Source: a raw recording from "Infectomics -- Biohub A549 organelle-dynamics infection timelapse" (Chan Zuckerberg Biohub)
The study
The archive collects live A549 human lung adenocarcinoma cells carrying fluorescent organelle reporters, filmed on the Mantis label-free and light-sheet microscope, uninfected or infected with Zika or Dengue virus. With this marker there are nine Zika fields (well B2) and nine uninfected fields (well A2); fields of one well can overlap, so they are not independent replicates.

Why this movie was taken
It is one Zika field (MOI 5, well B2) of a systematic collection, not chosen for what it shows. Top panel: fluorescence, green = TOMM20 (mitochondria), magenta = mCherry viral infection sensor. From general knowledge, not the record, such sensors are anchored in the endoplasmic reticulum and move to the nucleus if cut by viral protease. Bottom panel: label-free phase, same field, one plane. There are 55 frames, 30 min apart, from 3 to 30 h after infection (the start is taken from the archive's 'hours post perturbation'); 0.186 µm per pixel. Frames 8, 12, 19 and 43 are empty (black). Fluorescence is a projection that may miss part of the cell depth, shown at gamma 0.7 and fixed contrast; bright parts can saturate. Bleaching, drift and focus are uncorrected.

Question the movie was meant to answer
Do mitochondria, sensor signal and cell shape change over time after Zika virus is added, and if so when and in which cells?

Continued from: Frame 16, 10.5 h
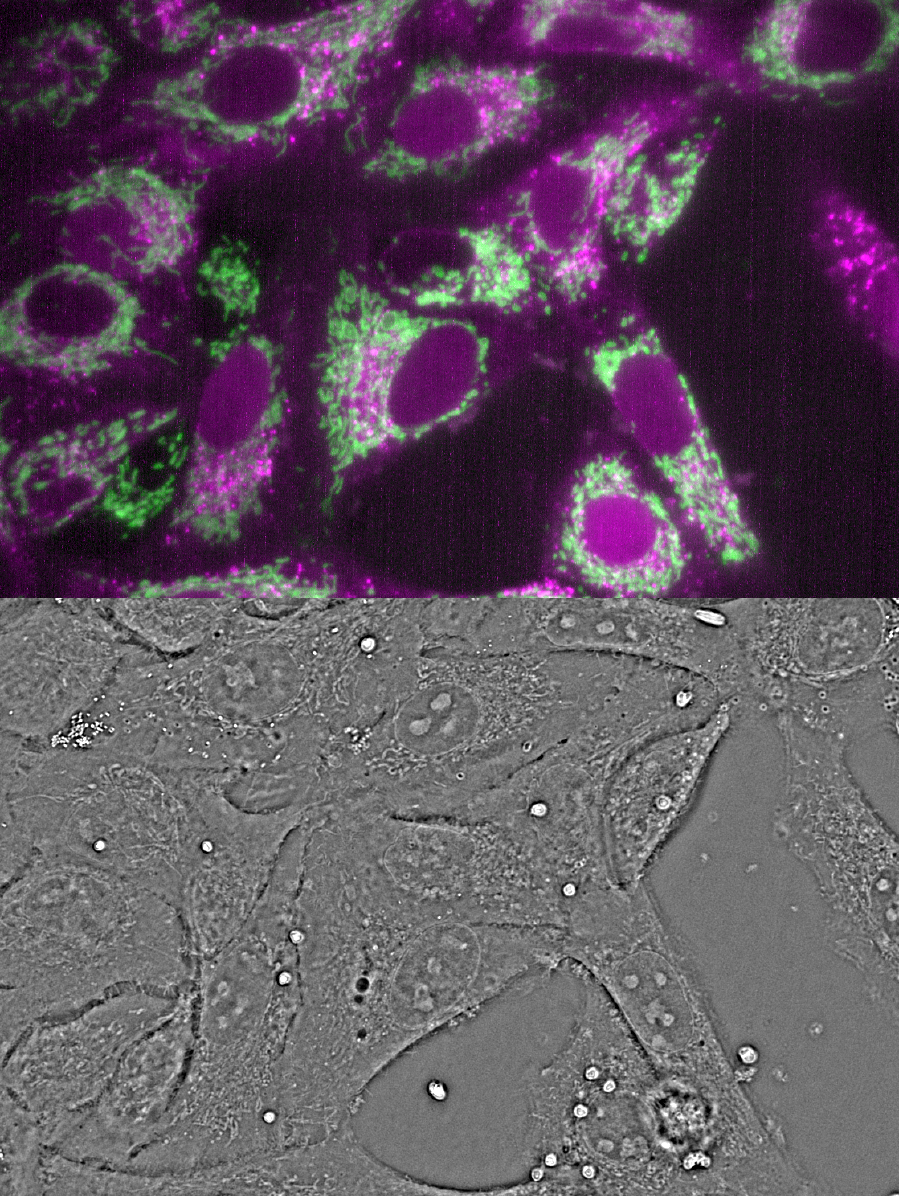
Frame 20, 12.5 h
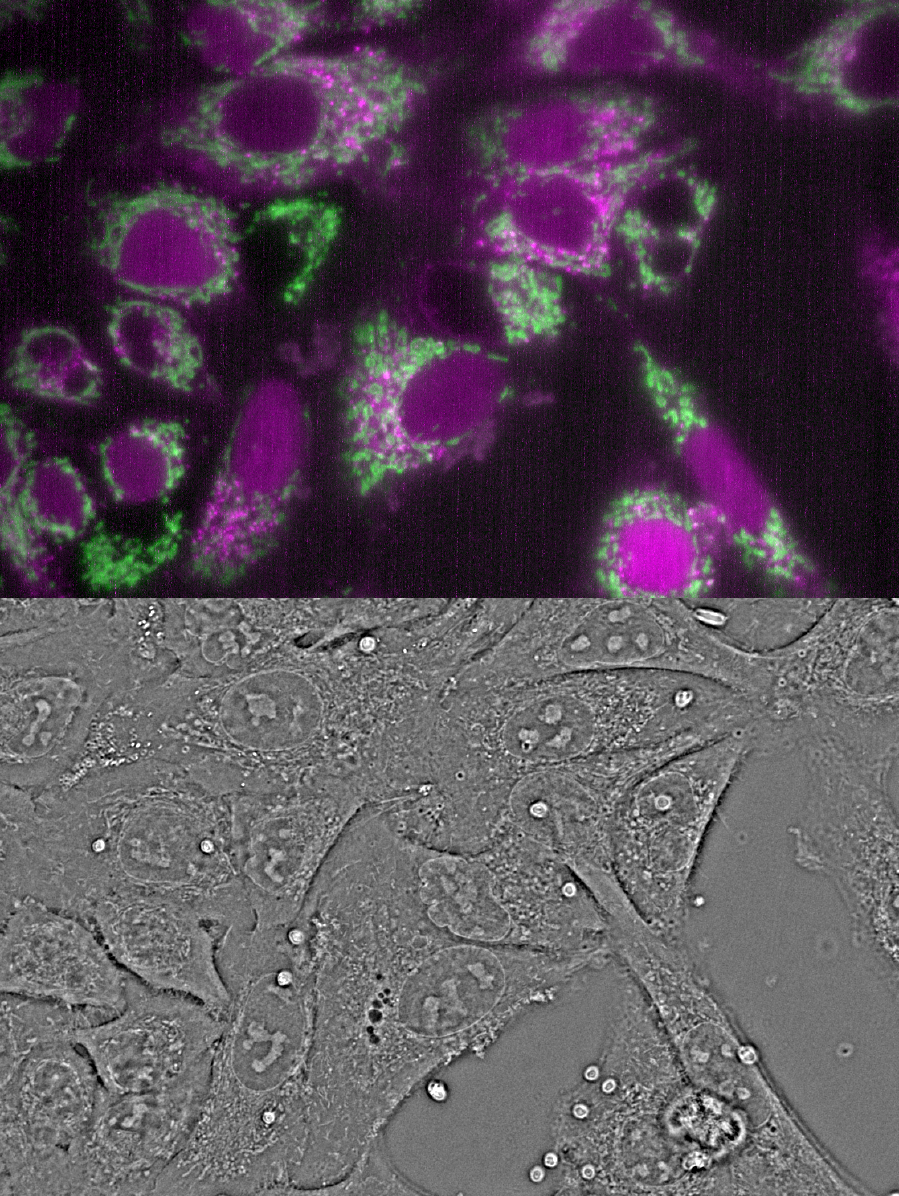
Infection-type sensor signal and continued cell division now coexist in this sheet. The round-nucleus edge cell's nuclear mCherry rises through every frame, to nearly four times its early level, and is still climbing, while its mitochondria remain a ring of short pieces. A steady rise over several hours makes protease cleavage the likeliest cause. It is no longer alone: the elongated edge cell's nucleus is now more than twice as bright as at 3 to 6 h, as is that of a slender cell inside the sheet beside the divided sensor-dark cell. A further interior cell's nucleus, encircled by mitochondria, brightens steadily from about 9.5 h to an even fill.

Two cells below that one divide. One is a rounded pair at 11.0 h that re-spreads as small daughters; the other splits between 11.5 and 12.5 h. The daughters' nuclear mCherry needs care, because nuclei reform around soluble protein after mitosis.

The elongated edge cell also stretches along the gap as its nucleus narrows and advances, leaving mitochondria at both ends. The vacuolated cell shows a fresh chain of vacuoles, so their earlier apparent loss was not lasting. Its dim neighbour packs its mitochondria into one block beside a still-dark nucleus, so that rearrangement remains unlinked to sensor cleavage.

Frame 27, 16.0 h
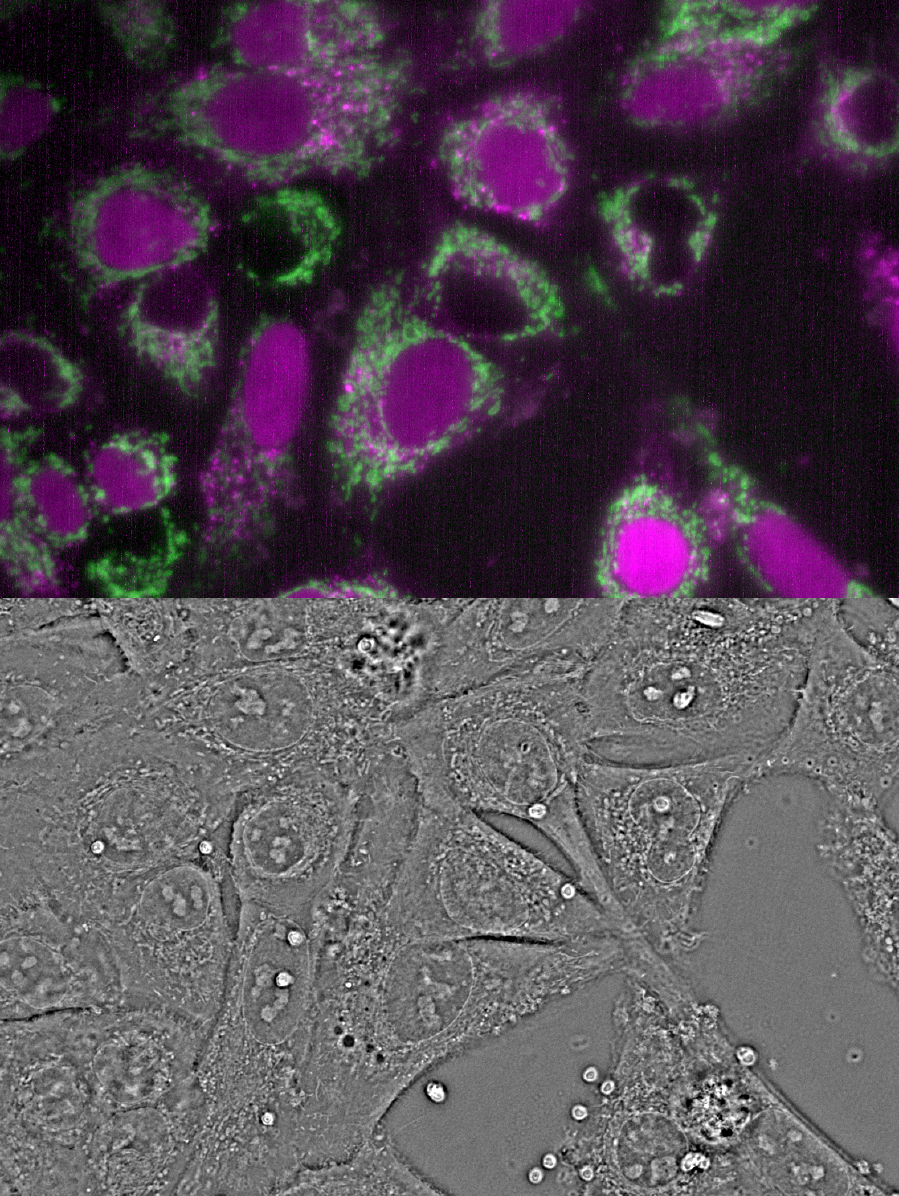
The dim cell next to the vacuolated cell unpacks its mitochondria, so their compaction was reversible, not a step toward collapse. The TOMM20 block holds until 13.5 h, fans along one side of the nucleus by 14.0 to 15.0 h, then arcs around most of it by 16.0 h as the cell spreads and separates from the cell above. Motor transport during respreading probably explains this. Its nucleus stays dark, so there is still no sensor evidence of infection there.

Sensor relocation meanwhile spreads to more cells. The round-nucleus edge cell keeps brightening, still without visible network collapse or death. The migrating cell above the dim one gains about half again in nuclear mCherry, and the slender interior cell and the large upper cell also rise. The vacuolated cell increases only slightly. Because the bean-shaped nucleus nearby stays dark although its cytoplasm carries sensor, the response is cell by cell rather than a brightness change. The TOMM20-bright daughters remain dark, but they have almost no mCherry anywhere and cannot report.

From 14.5 h a granular, out-of-focus body lies over cells at the upper border, probably a dead or detached cell that came from outside the field.

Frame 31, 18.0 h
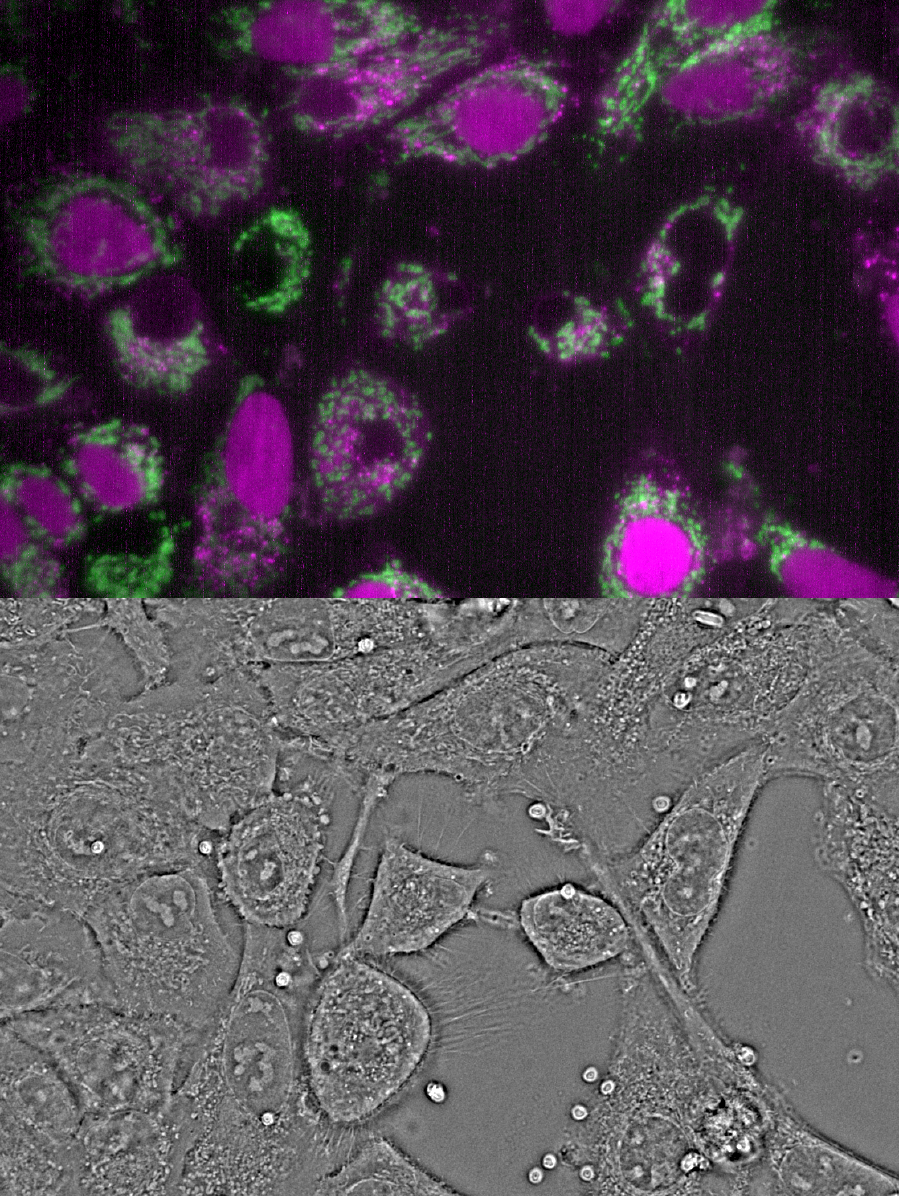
Cell division, not collapse, is opening this part of the sheet. The dim cell rounds from 16.5 h and scatters its TOMM20-labelled mitochondria into short pieces by 17.0 h. By 17.5 h it is two daughters joined by a thin bridge, and at 18.0 h they are starting to re-spread. Its earlier mitochondrial packing was therefore not lasting damage.

The vacuolated cell probably follows it into mitosis. Its nuclear mCherry persists through 17.0 h, then is abruptly lost at 17.5 h as its mitochondria fragment. By 18.0 h the cell is rounded with retraction fibres and a small central zone lacking mCherry. Nuclear envelope breakdown would release soluble sensor while condensed chromosomes exclude it, so this loss does not show that infection has cleared. Early death is less likely without blebbing, but daughters must confirm division.

The large upper cell contracts and also loses nuclear mCherry by 17.5 h. Two dim-nucleus cells lie there at 18.0 h, possibly daughters, though the split is unseen. The round-nucleus edge cell's nuclear mCherry reaches the recording's ceiling between 17.0 and 18.0 h, roughly ten hours after it began to rise, and the cell stays intact; later increases there can no longer be read.

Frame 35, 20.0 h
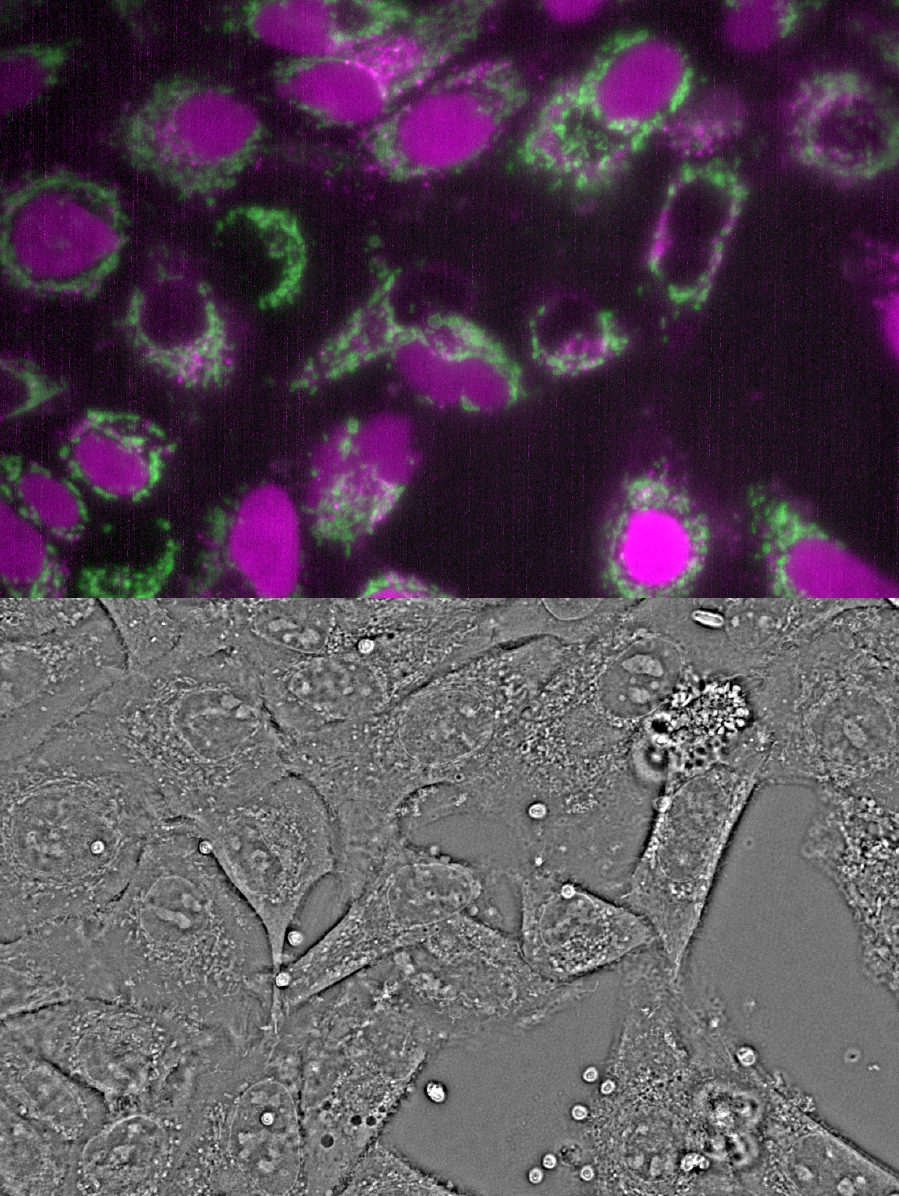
The vacuolated cell completes mitosis, supporting my reading that its mCherry loss was envelope breakdown. Two daughters are present at 18.5 h, their nuclei still only faintly filled; both fill evenly by 19.0 h as they spread, and their scattered mitochondria gather beside the nuclei. They probably inherited soluble sensor and imported it once their envelopes resealed. The dim cell's daughters re-form dark nuclei with faint mCherry rims, so mitosis alone does not fill nuclei, and the sensor state passes to both daughters. The two dim-nucleus upper cells also brighten, consistent with their being daughters.

A nuclear-mCherry cell at the upper edge of the gap dies abruptly. It looks intact at 18.5 h, is a blebbing mass at 19.0 h, and by 20.0 h is a granular remnant with faint mCherry and little TOMM20. Apoptosis, perhaps turning lytic, is likely. Its sensor signal makes viral killing plausible, but one death cannot establish it: the brighter round-nucleus edge cell remains intact.

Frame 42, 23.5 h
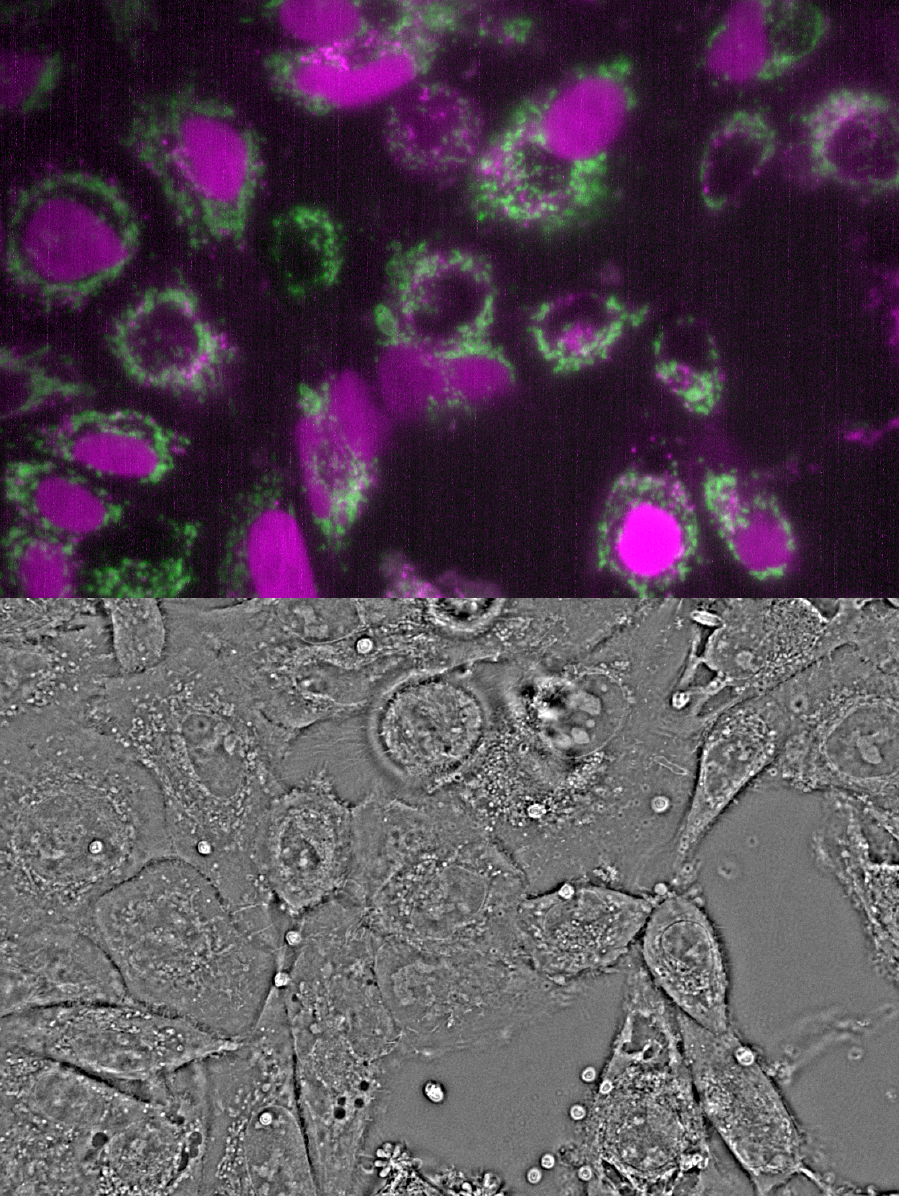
Nearby cells divide while another sensor-positive cell appears to die, so divisions and deaths continue side by side. The bean-nucleus cell spanning the gap rounds at 21.0 h with its mitochondria scattered, is two blebbing daughters on a thin bridge by 21.5 h, and re-spreads with dark nuclei, again showing that the sensor state is inherited.

The strongly sensor-positive elongated cell beside the saturated one also enters mitosis. It loses nuclear mCherry as its mitochondria scatter at 22.0 h, rounds at 22.5 h, and at 23.0 h shows transient lobes. By 23.5 h a smaller spread cell lies there with a refilled nucleus; its sister is probably off-field. A nuclear-mCherry cell below the upper cluster follows: its chromatin condenses and its nuclear signal drops at 22.5 h, and it is rounded by 23.0 h, though no split is visible yet.

At the lower border, a cell with nuclear mCherry becomes a bubbly, lobed mass by 23.0 h, its sensor reduced to haze. A second such death strengthens, without proving, viral killing. The earlier remnant now lies over a living neighbour.

The saturated edge cell narrows and gains large vacuoles, but clear vacuoles also appear in the cell with almost no sensor in the lower corner, so vacuolation cannot be tied to cleavage.

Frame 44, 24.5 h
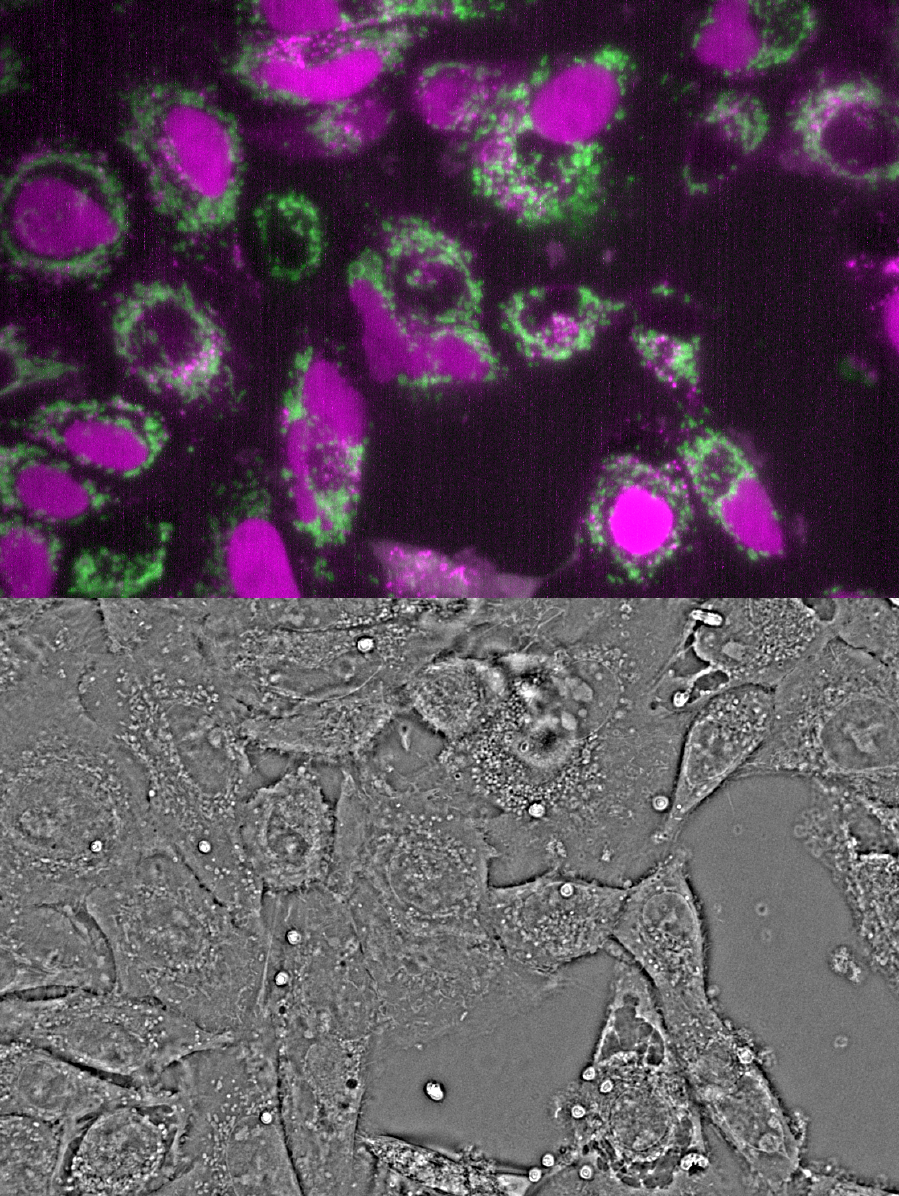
The sensor-positive cell below the upper cluster completes mitosis, as its earlier loss of nuclear mCherry suggested. By 24.5 h the rounded mass has become two re-spreading daughters with mCherry again in their nuclei and mitochondria gathering nearby, so cells with the sensor signal can still divide.

The lower-border cell has not regained normal organisation. Its lobed mass gives way to a flattened, tapered body with a thin process, in which mCherry is diffuse with bright puncta and neither a nucleus nor a mitochondrial network can be made out. That favours a damaged or dying cell over recovery, although an incoming cell cannot be excluded.

The saturated edge cell develops larger vacuoles toward its pointed end, while its nucleus stays intact and its short mitochondria still surround it. Viral ER stress is plausible, but the sensor-poor cell in the lower corner now has the same clear spaces around a granular perinuclear body. Bead- and ring-shaped mitochondria look clearer, and many nuclei brighter, than an hour earlier; this abrupt gain probably reflects focus or illumination across the field. The earlier remnant rearranges over its living neighbour, consistent with engulfment but not proving it.

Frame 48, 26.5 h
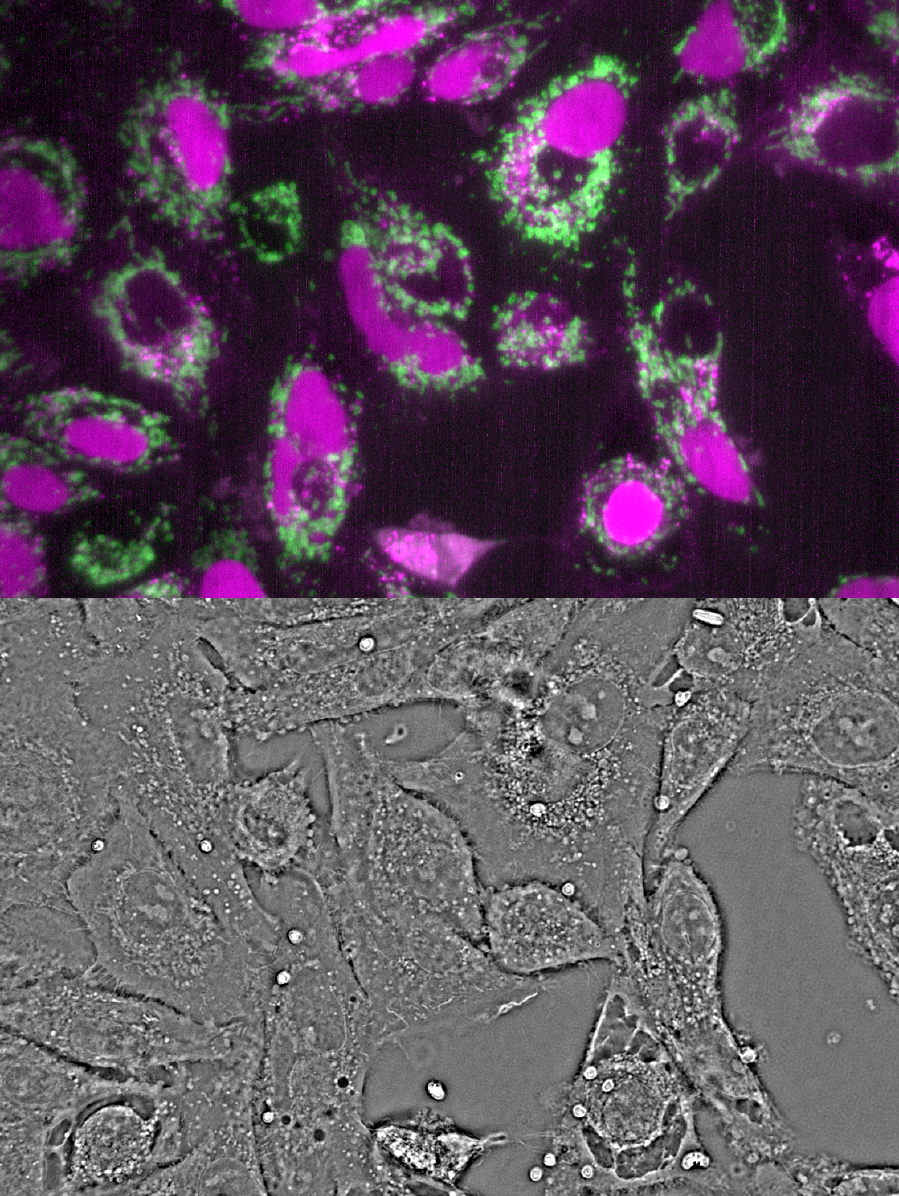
The lower-border cell is now failing outright. It keeps its tapered body until about 26.0 h, then contracts into a dense, granular mass by 26.5 h. mCherry fills the body without a distinct nucleus, and almost no TOMM20 network remains. That fits a slow death with the barrier between nucleus and cytoplasm lost; a viral cause is plausible but unproven.

The saturated edge cell's vacuoles now surround its granular perinuclear cytoplasm, not just its pointed end, while its beaded mitochondria hug an intact nucleus. Spread over hours, this looks like progressive vacuolation, possibly from viral ER stress, without death yet. The sensor-poor cell in the lower corner shows the same architecture, with clear spaces framing a rounded, granular perinuclear body.

The remnant over the upper cell loses its large lobes and shrinks, consistent with digestion after engulfment, though it could be breaking up or detaching. The cell beneath survives, with many ring-shaped mitochondria around a dark hollow beside its bright nucleus. The small TOMM20-bright cell beyond the central group rounds up with its mitochondria packed. It descends from the cell with almost no sensor, so its dark nucleus says nothing about whether it is infected.

